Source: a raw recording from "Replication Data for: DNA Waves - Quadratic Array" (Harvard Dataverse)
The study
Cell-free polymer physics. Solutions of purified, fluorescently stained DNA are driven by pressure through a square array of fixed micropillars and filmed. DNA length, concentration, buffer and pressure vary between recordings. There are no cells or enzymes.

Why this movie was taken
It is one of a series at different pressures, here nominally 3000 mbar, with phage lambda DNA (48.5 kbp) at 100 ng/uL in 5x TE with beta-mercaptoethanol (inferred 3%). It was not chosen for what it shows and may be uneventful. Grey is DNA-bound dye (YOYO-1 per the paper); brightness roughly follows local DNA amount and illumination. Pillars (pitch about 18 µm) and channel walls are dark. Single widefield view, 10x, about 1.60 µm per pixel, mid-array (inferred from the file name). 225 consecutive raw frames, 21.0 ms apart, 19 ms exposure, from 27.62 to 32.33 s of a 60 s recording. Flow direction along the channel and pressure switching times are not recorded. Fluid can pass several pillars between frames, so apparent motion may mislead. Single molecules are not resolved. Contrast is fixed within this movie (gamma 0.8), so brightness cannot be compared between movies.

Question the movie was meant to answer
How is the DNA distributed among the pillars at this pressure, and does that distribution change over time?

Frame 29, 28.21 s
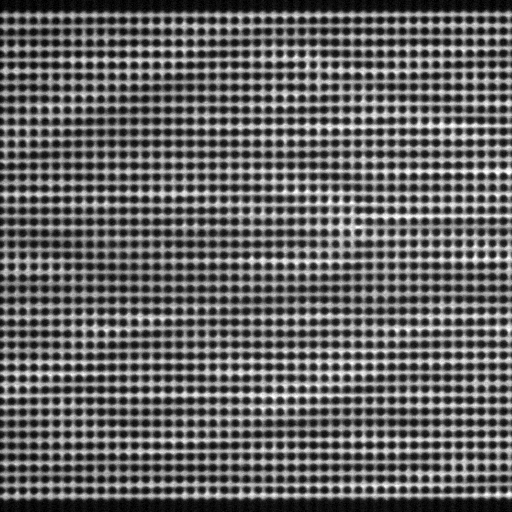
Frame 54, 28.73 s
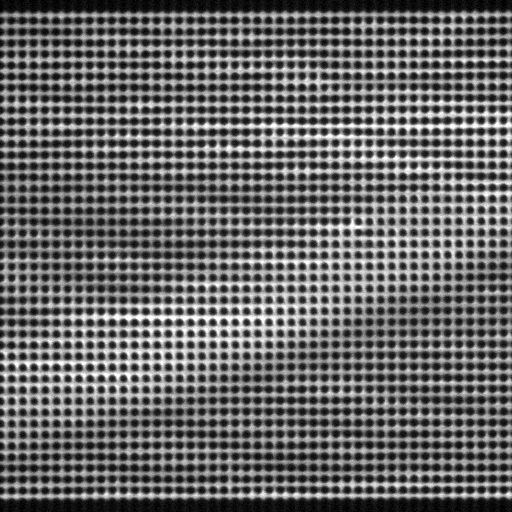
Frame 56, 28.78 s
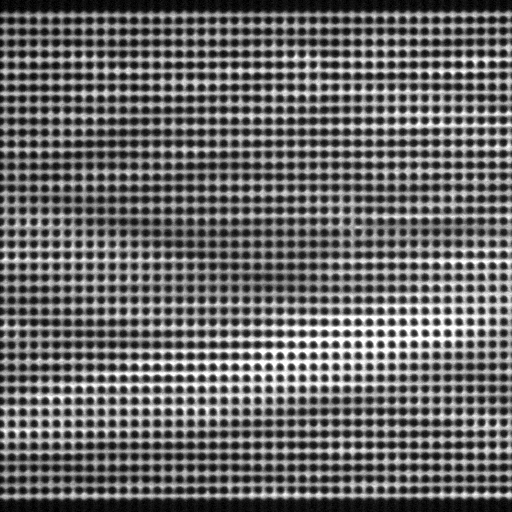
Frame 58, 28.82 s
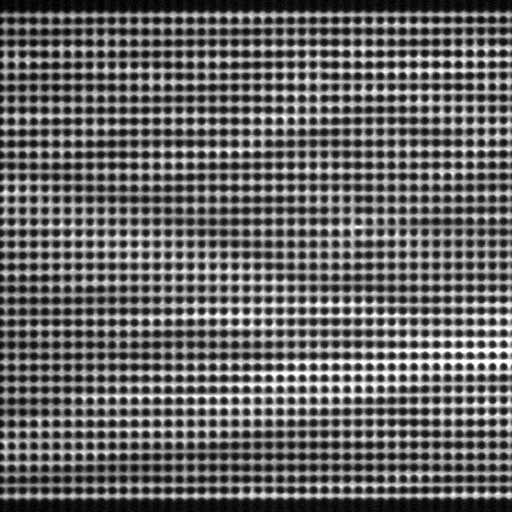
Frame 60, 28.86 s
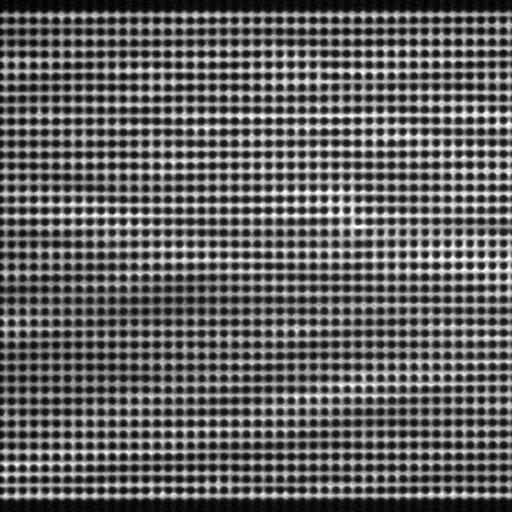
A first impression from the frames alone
One of the two mirror-image band tilts dominates in a nominally symmetric array. Seen: every listed dense band (for example 28.78, 29.55, 30.06, 30.84, 32.33 s) leans the same way and sweeps toward the wall farther from the pinned spot, while the opposite tilt appears only as weaker arms. The earlier measurement gives about 90% usual tilt among strongly filled gaps in the far half and 70% in the other. Established: related work reports both mirror-image waves with equal probability around circular pillars [PMC10603618]. Inference: a small symmetry breaker, such as the defect, a slight array-to-channel misalignment, the inlet geometry or a wave arriving from upstream, selects one tilt.

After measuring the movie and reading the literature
DNA waves switch tilt at a stuck spot
In both recordings that show DNA waves, the bands lean one way below a stuck bright spot and tend to lean the other way just above and upstream of it, so the preferred tilt depends on position and is not a handedness of the whole pillar array.

First, what is missing: no recording shows waves without the stuck spot, flow was not reversed, and there is one device field. Cause is untested.

DNA driven fast through a square array of round pillars forms moving dense bands; work from the same group says two mirror-image tilts are equally likely. The first reader saw one tilt dominate. I reduced each movie to one value per pillar cell and measured tilt from gradients, Fourier power and connected bands.

In aggregate the dominance is real at 3000 mbar: 91% of dense cells on the far side of the spot and 72% on the near side have the usual tilt, with strong bands 11 to 0 below the spot and 3 to 1 above. Weaker bands below are less pure, for example 16 to 3.

It is not a property of the whole array. Just upstream and above the spot the opposite tilt prevails, in 5 of 5 time blocks and 92% of frames at 3000 mbar, and 5 of 5 and 96% at 1500 mbar. When every one of 837 positions is tested as the meeting point of the two arms, the spot is best in 2 of 2 wave movies, in both halves of each and with three normalisations, so averaging, normalising or the choice of half did not create it. At 1500 mbar the bands are cleanly split: 15 of 15 usual below and 4 of 4 opposite above at the lowest threshold. The three movies without waves show no such apex there.

Evidence against a simple reading is also clear. At 3000 mbar the opposite wedge is made of weak fluctuations; strong dense cells inside it keep the usual tilt (66% at >0.2, 10 of 10 at >0.3). The usual tilt is already strong at the left edge. The row where the sign changes matches the spot only in the columns just upstream; further upstream it drifts towards or past mid-channel.

Of the reader's candidates, misalignment is disfavoured (hundredths of a degree). A local role for the spot fits both movies, and bands arriving from upstream fit the overall excess at 3000 mbar; both may act. The flow is rightward at 222-800 mbar and by inference at higher pressure, which puts the chevron upstream; waves travelling upstream from a cylinder are known (Qin et al., cited in PMC10893274). The spot is bright only in the two wave movies, so it may instead be debris that arrived between runs or material gathered where waves meet.

The source paper could not be read. Nearest opened is PMC10603618, where pillar shape selects one tilt device-wide. What would be new is opposite tilts meeting at one pinned object.

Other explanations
These are not exclusive, so probabilities need not sum to 1.

1. Waves selected upstream or by the inlet, as the main reason for the overall '/' excess at 3000 mbar: about 0.5. For: '/' at the left edge in both halves of the channel. Against, at 1500 mbar: '/' is weak there (blocks 0.10-0.19) and stronger near the spot (0.43-0.48). Can coexist with local splitting by the spot.

2. Reversed causation (two wave families meet and leave material at the apex): about 0.2, not excluded. The spot is bright only in the 2 wave movies: gap/reference 1.23-1.28 and 1.30-1.31, against 1.02-1.07 in the three others. Debris arriving between runs would look the same; run order was not verified.

3. Array misalignment or built-in chirality: about 0.05. Rows lie at -0.107 to -0.120 deg, walls at -0.081 to -0.113, columns at about -0.065, i.e. up to about 0.05 deg of shear, alike in all five movies. A uniform handedness cannot by itself give opposite arms.

4. Chance run of bands: disfavoured below the spot (15 of 15 in each movie); open for the upper half at 3000 mbar (49% of frames '/', few bands).

5. Channel-centre chevron: disfavoured near the spot, since row 21.0 is outside both intervals, but the 9-17 column crossings (20.2 and 19.6) lie nearer the centre.

6. Rolling shutter or motion blur: inferred too small to reverse an 18 deg band; cannot give opposite signs above and below.

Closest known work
Nearest opened: PMC10603618 (passages read). Same: DNA waves with two mirrored tilts, equally likely around circular pillars; breaking pillar symmetry makes one dominate. Differs: selection there is device-wide, by triangular pillars.

PMC10893274 (passages read). Same: lambda DNA waves in quadratic arrays; waves highly sensitive to disorder; quadratic arrays show no local bias on 30 s averaging; specks called fabrication defects in the Figure 1 caption; it cites Qin et al. for an elastic wave propagating upstream from a cylinder. Differs: no link between a speck and wave tilt in the passages read.

PMC9611613 (passages read): wave peaks in DLD arrays; no defect and tilt link in the matches.

PMC6368571 and PMC9709659 (not opened, abstracts only): elastic waves between two obstacles; asymmetric flow past one cylinder.

Left as new, if real: opposite tilts meeting at one pinned object in an array of round pillars.

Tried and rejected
- Normalisation artefact: ratio to time mean, log-median and unnormalised fluctuations all give the spot as best apex.
- Excerpting: each half of each 4.7 s excerpt gives the same apex within one row. The rest of the 60 s recordings was not available.
- Window choice: my columns 18-30 were post hoc, so I added the 837-position placebo.
- Array misalignment: only hundredths of a degree.
- Second bright spot near (320,80) at 3000 mbar: no clear apex found there; not claimed.
- Broken pillar: pillars at the spot look lighter only at 1500 and 3000 mbar, so a fixed fabrication defect is not shown.
- Small biases without waves: 222 mbar has 68% of frames '/' and asymmetry +0.07 whole field; 800 and 522 mbar row profiles dip to -0.09 and -0.08. All are far below the wave movies' values.
- Whole-field lag correlation for speed at high pressure: static structure and aliasing.

